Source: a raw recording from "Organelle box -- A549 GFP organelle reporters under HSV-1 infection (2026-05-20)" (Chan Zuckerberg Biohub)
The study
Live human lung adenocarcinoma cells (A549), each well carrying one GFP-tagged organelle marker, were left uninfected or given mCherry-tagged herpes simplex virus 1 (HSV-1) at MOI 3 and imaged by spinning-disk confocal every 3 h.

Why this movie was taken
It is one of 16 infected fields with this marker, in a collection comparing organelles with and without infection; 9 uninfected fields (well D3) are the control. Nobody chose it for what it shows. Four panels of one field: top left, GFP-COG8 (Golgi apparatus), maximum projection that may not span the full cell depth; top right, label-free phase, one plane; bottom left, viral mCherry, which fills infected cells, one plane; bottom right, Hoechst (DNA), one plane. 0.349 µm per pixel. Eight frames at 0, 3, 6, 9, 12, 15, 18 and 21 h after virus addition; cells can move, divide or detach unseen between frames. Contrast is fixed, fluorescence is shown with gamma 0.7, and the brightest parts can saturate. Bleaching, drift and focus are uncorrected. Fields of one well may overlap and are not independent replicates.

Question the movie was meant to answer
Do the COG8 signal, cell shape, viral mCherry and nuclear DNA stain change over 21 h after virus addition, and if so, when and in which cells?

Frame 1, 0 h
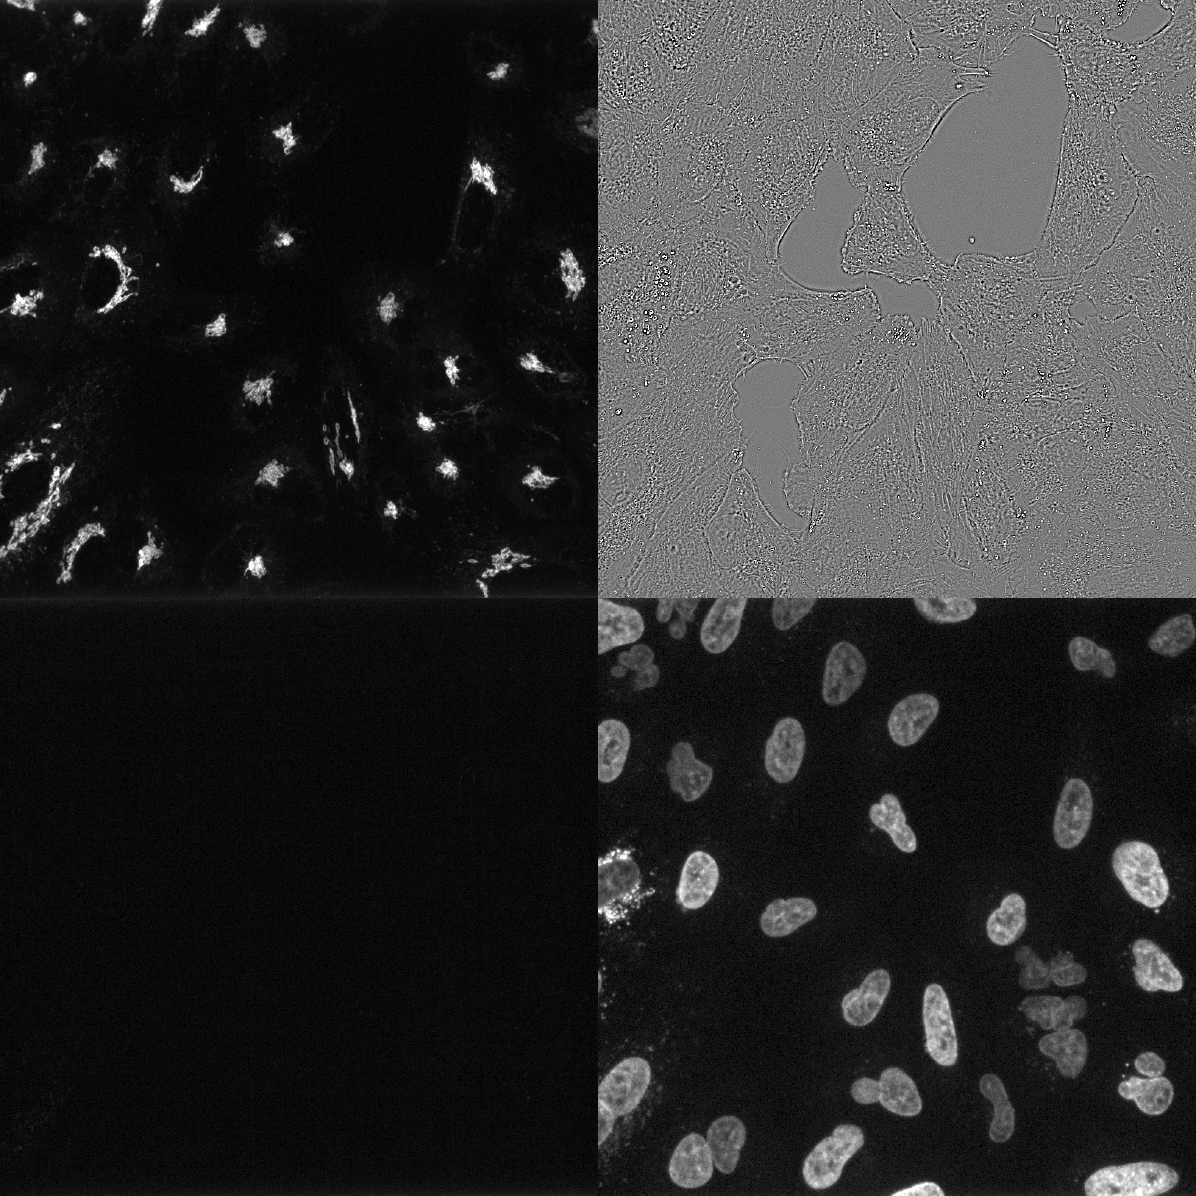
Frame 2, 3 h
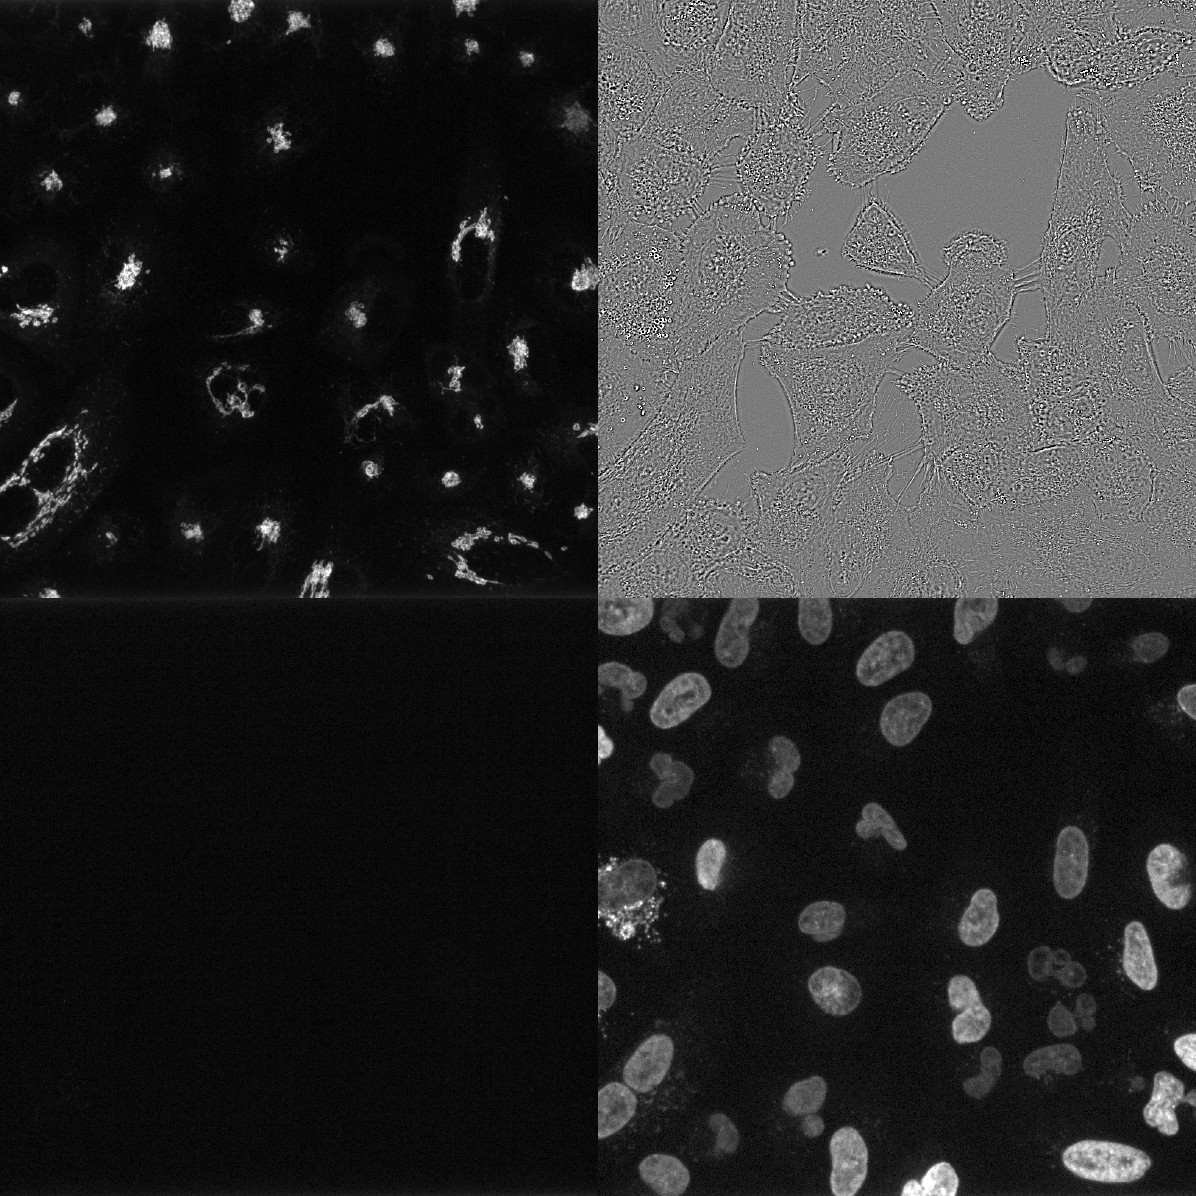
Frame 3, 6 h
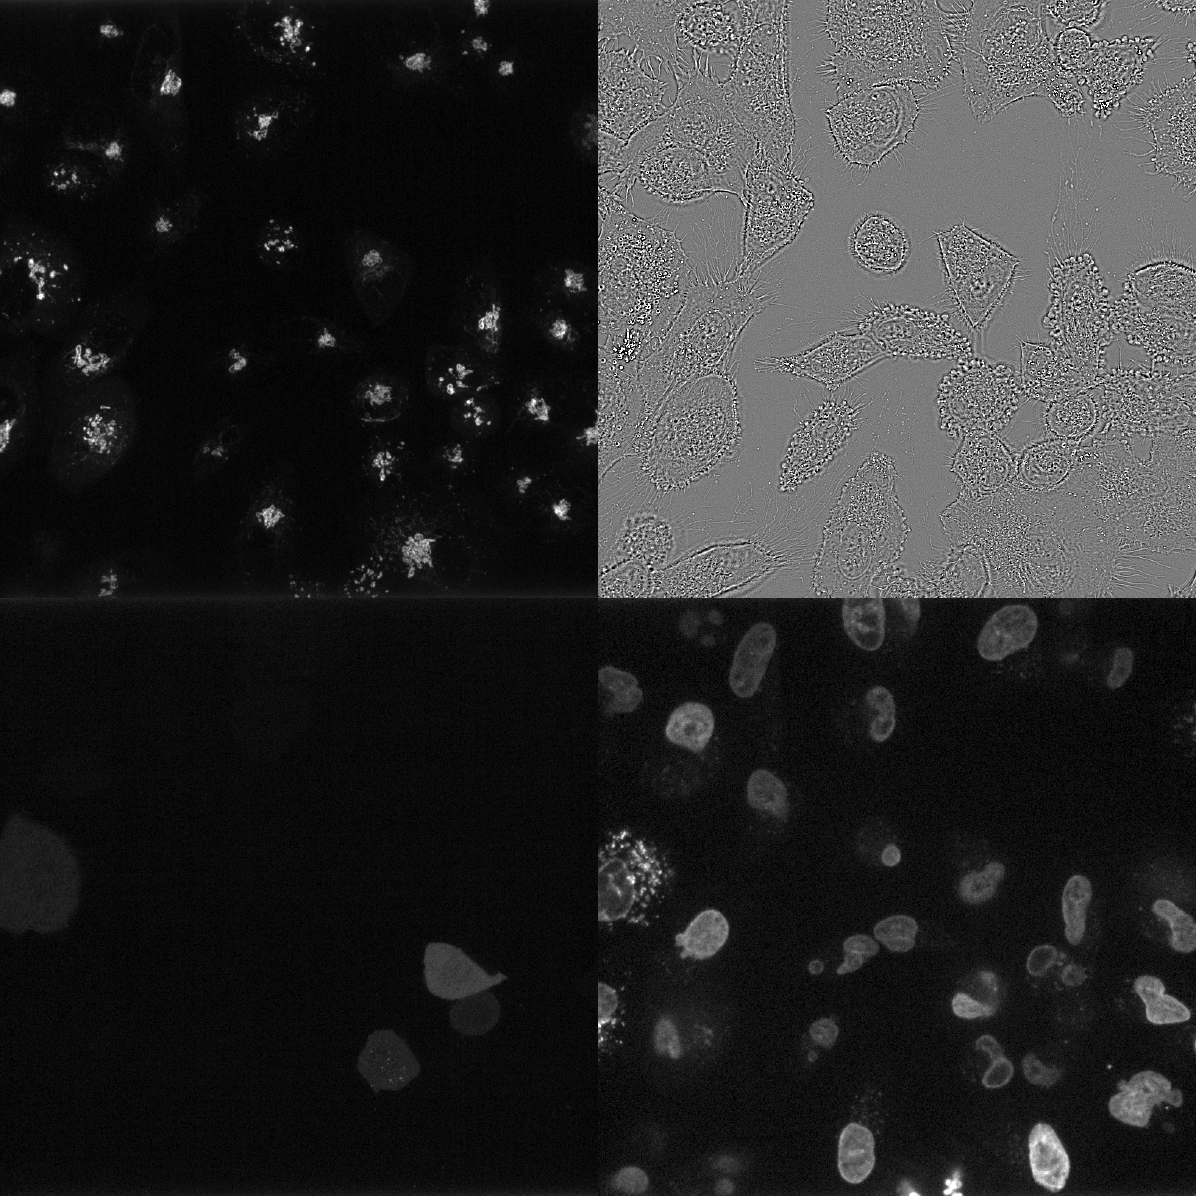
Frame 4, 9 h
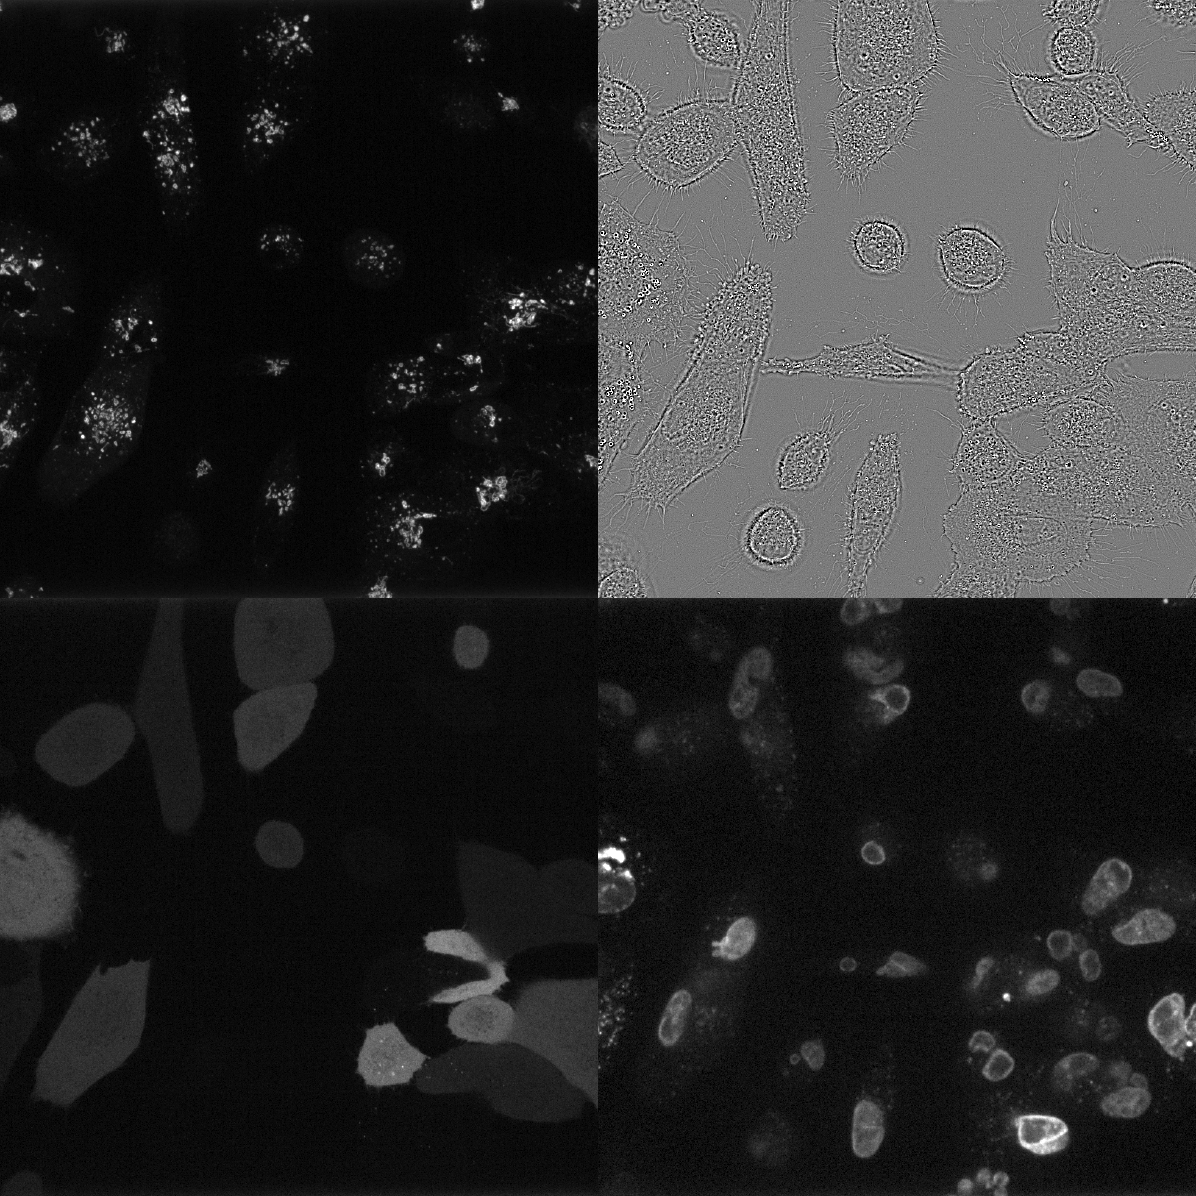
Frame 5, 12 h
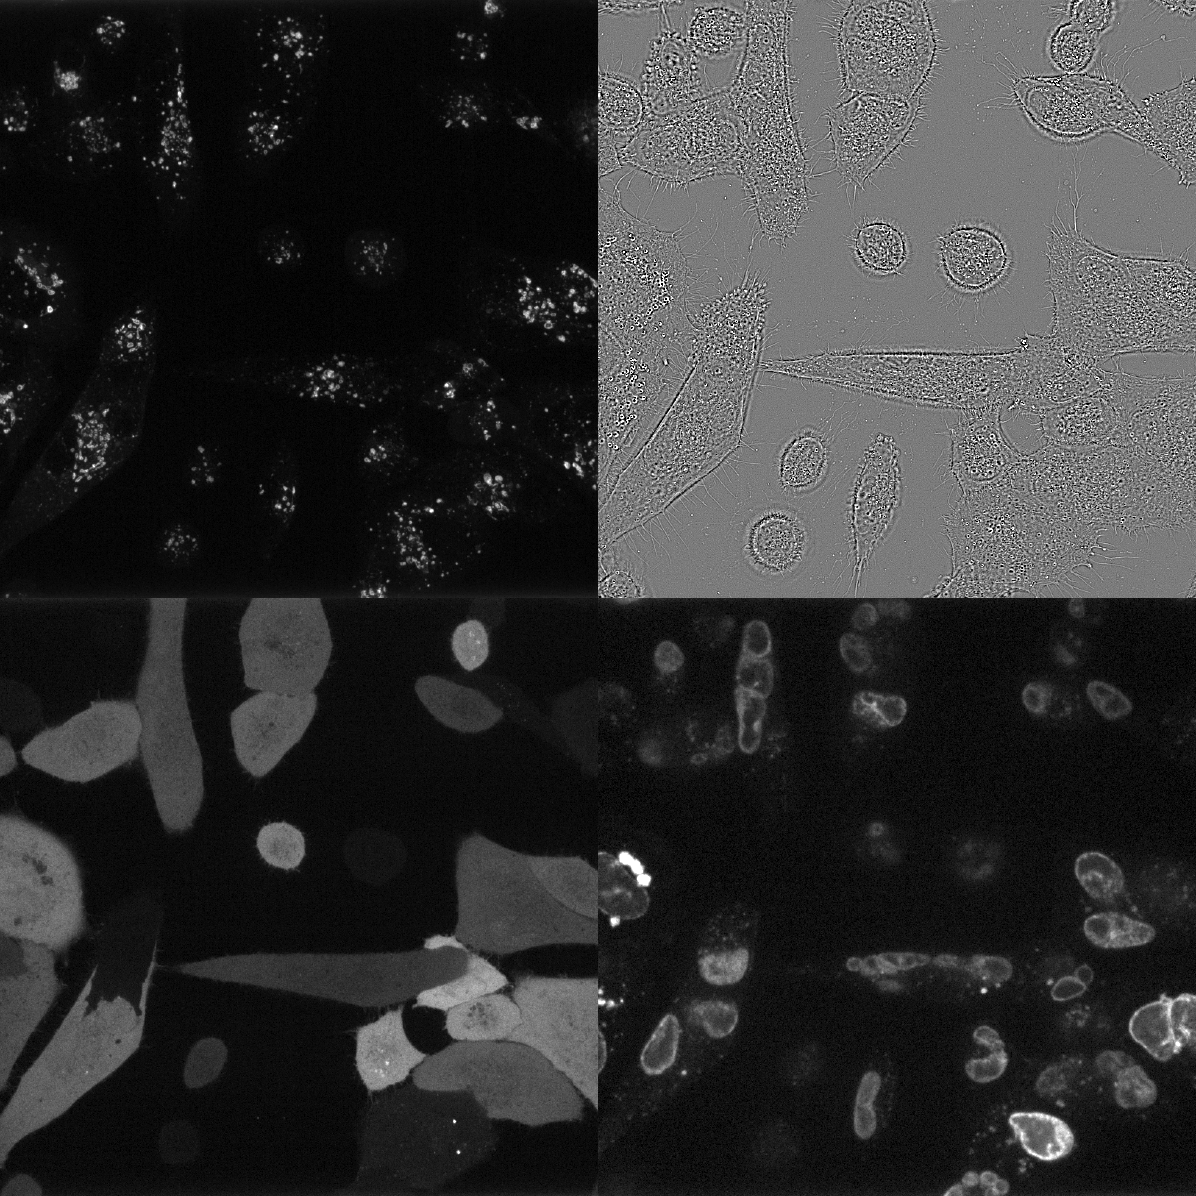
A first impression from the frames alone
Cells contract and bleb hours before most show any viral reporter. Frames: margins draw in by 3 h with no mCherry, and by 6 h most cells have shrunk and many bleb, while only four clearly express the reporter. The notes record the same in a second infected field and its absence in two uninfected fields. Inference: this may be a response to entry or immediate-early expression, to factors in the inoculum, or to a signal spread between cells. Reporter lag alone could also explain the order.

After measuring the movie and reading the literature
Herpes-infected cells shrink before their infection marker lights
In three fields of one herpesvirus-treated well, the lung-cell sheet draws back between 3 and 6 h, when only about a tenth to a quarter of the cell area shows the virus's red marker; most of it turns red later, so a slow marker is the likeliest reason, though this was not tested.

What needs saying first: the tests that would decide the cause, an immediate-early stain and a mock or inactivated inoculum, are not in this dataset. Each condition is one well. The order of events is seen; its cause is inferred.

A549 cells start as a spread sheet with a few holes. In 3 of 3 uninfected fields the holes close by 9-12 h. In 3 of 3 infected fields cover is flat to 3 h, then falls by 0.15, 0.14 and 0.08 by 6 h and further by 9 h. Cells part from neighbours and leave fibres on the substrate.

Two parts of the first account need narrowing. By 3 h there is no net retraction in any of the 3 fields, only stalled spreading with some drawn-in margins. At 6 h the main field has four bright reporter cells and at least four dim ones among 31 sites. Even so 23 of 31 are dark, and 45-74% of the eventual loss of cover is complete when 9-27% of cell area is positive.

Reporter lag is the simplest reading. Of the 23 dark sites, 18 are positive at 12 h and 19 at 21 h; four are not, and 12-23% of cell area is still dark at the end. Sites are fixed positions, so this supports but does not prove that each shrunken cell was infected. By eye, Golgi dispersal and nuclear change also begin near 6 h. In print, ICP0 is visible at 2-3 h, before a late reporter, and mCherry onset scatters by over 3 h. An inoculum factor, entry signalling and bystander effects remain open.

Could the processing make it? The gaps are real in the phase plane, but phase is one plane, so cells that round up out of it may look smaller than they are. mCherry is one plane, gamma-coded and clipped at the black point, which can hide dim signal and lengthen the apparent lag. GFP projection does not enter the measurement. Three-hour sampling hides the true onset.

Blebbing is the only possible departure from print, where it is late. Eight of 31 cells bleb at 6 h, none reporter-positive, against 8 of 23 others; p = 0.08, unblinded, one field. I do not claim it. Early virus-induced contraction is established for vaccinia, and rounding is standard for HSV-1. I found no plot of HSV-1 cell area against reporter onset at 3-6 h; the nearest label-free study skipped from 0 to 8 h. Its main use is as a caution that this mCherry probably understates early infection.

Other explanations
1. Inoculum factor (medium, serum, stock debris, cytokines), about 10%. For: the record names no mock inoculum for D3, and spreading already stalls by 3 h (3 of 3 fields). Against: no net loss before 3 h and staggered onset between cells. Not excluded. 
2. Entry or virion-delivered protein signal before viral gene expression, about 7%. For: entry signalling to Rho GTPases and myosin is reviewed in PMC5850386. Against: most loss comes at 3-9 h. Not excluded at this sampling. 
3. Signal to, or mechanical pull on, uninfected bystanders, about 6%. For: 4 of 23 dark sites never turn positive. Against: the other 19 do. 
4. Focus, light damage or well-position artefact, about 2%. Against: 3 of 3 D3 fields close under the same imaging.

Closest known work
Nearest: PMC7948757 (opened at keywords): dual-reporter HSV-1; eYFP-ICP0 at 2-3 h, late gC-mCherry later; rounding usually in stage 3, blebbing in stage 4, Golgi compaction then fragmentation. Same: rounding, blebbing, Golgi change, early-to-late reporter gap. Differs: blebbing there is late; here 8 of 8 blebbing cells scored at 6 h are reporter-dark, but our reporter's class is unknown, so the stages may not conflict. 
PMC6249643 (opened): label-free live HSV-1-GFP in HeLa, MOI 10; CPE from 8-10 h; sampled at 0 then 8 h onward. Early contraction and blebbing shown for vaccinia, not HSV. 
PMC5671993 (opened): mCherry HSV-1 onset varies by more than 3 h between cells; the passages read do not compare shape. 
PMC5425256 (opened): vaccinia F11 drives ROCK-dependent contraction from 2 h. 
PMC10385634 (opened): ICP4-linked Rap1b/Cdc42/Rac1/cofilin remodelling in HSV-1-infected corneal cells, rising at 6 h. 
PMC5850386 (opened): review; US3 stress-fibre loss in alphaherpesviruses; says KSHV-TK RhoA-ROCK contraction is apparently not conserved in HSV-1. 
PMC8310316 (opened): HSV-1 plaque imaging, later events. 
PMC13431605 (abstract only): HSV-1 US3 needed for F-actin remodelling. 
Left as new: only the measured order, A549 sheet retraction against this mCherry at 3-6 h.

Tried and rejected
Texture thresholds of 5.5-9 counted fibres, haloes or noise as cell; replaced by 10-13. mCherry against the 0 h background overstated late positives because the floor rises to about 0.005 by 21 h, above the 0.0045 cut; redone with a per-frame cell-free floor, which flags 0-2% of cell-free pixels in infected fields. The 3-9 h values hardly changed. A stricter cut (floor + 0.015) gives 21 h positives of 0.73, 0.74 and 0.68. Automated nucleus counts and areas were dropped because rounded cells leave the Hoechst plane. Two edge discs gave negative values from shading (-5.7, -3.8 SD). Bleb against reporter (p = 0.08) is not claimed. Searches for early HSV-1 blebbing and for shape change before reporter found no direct match.

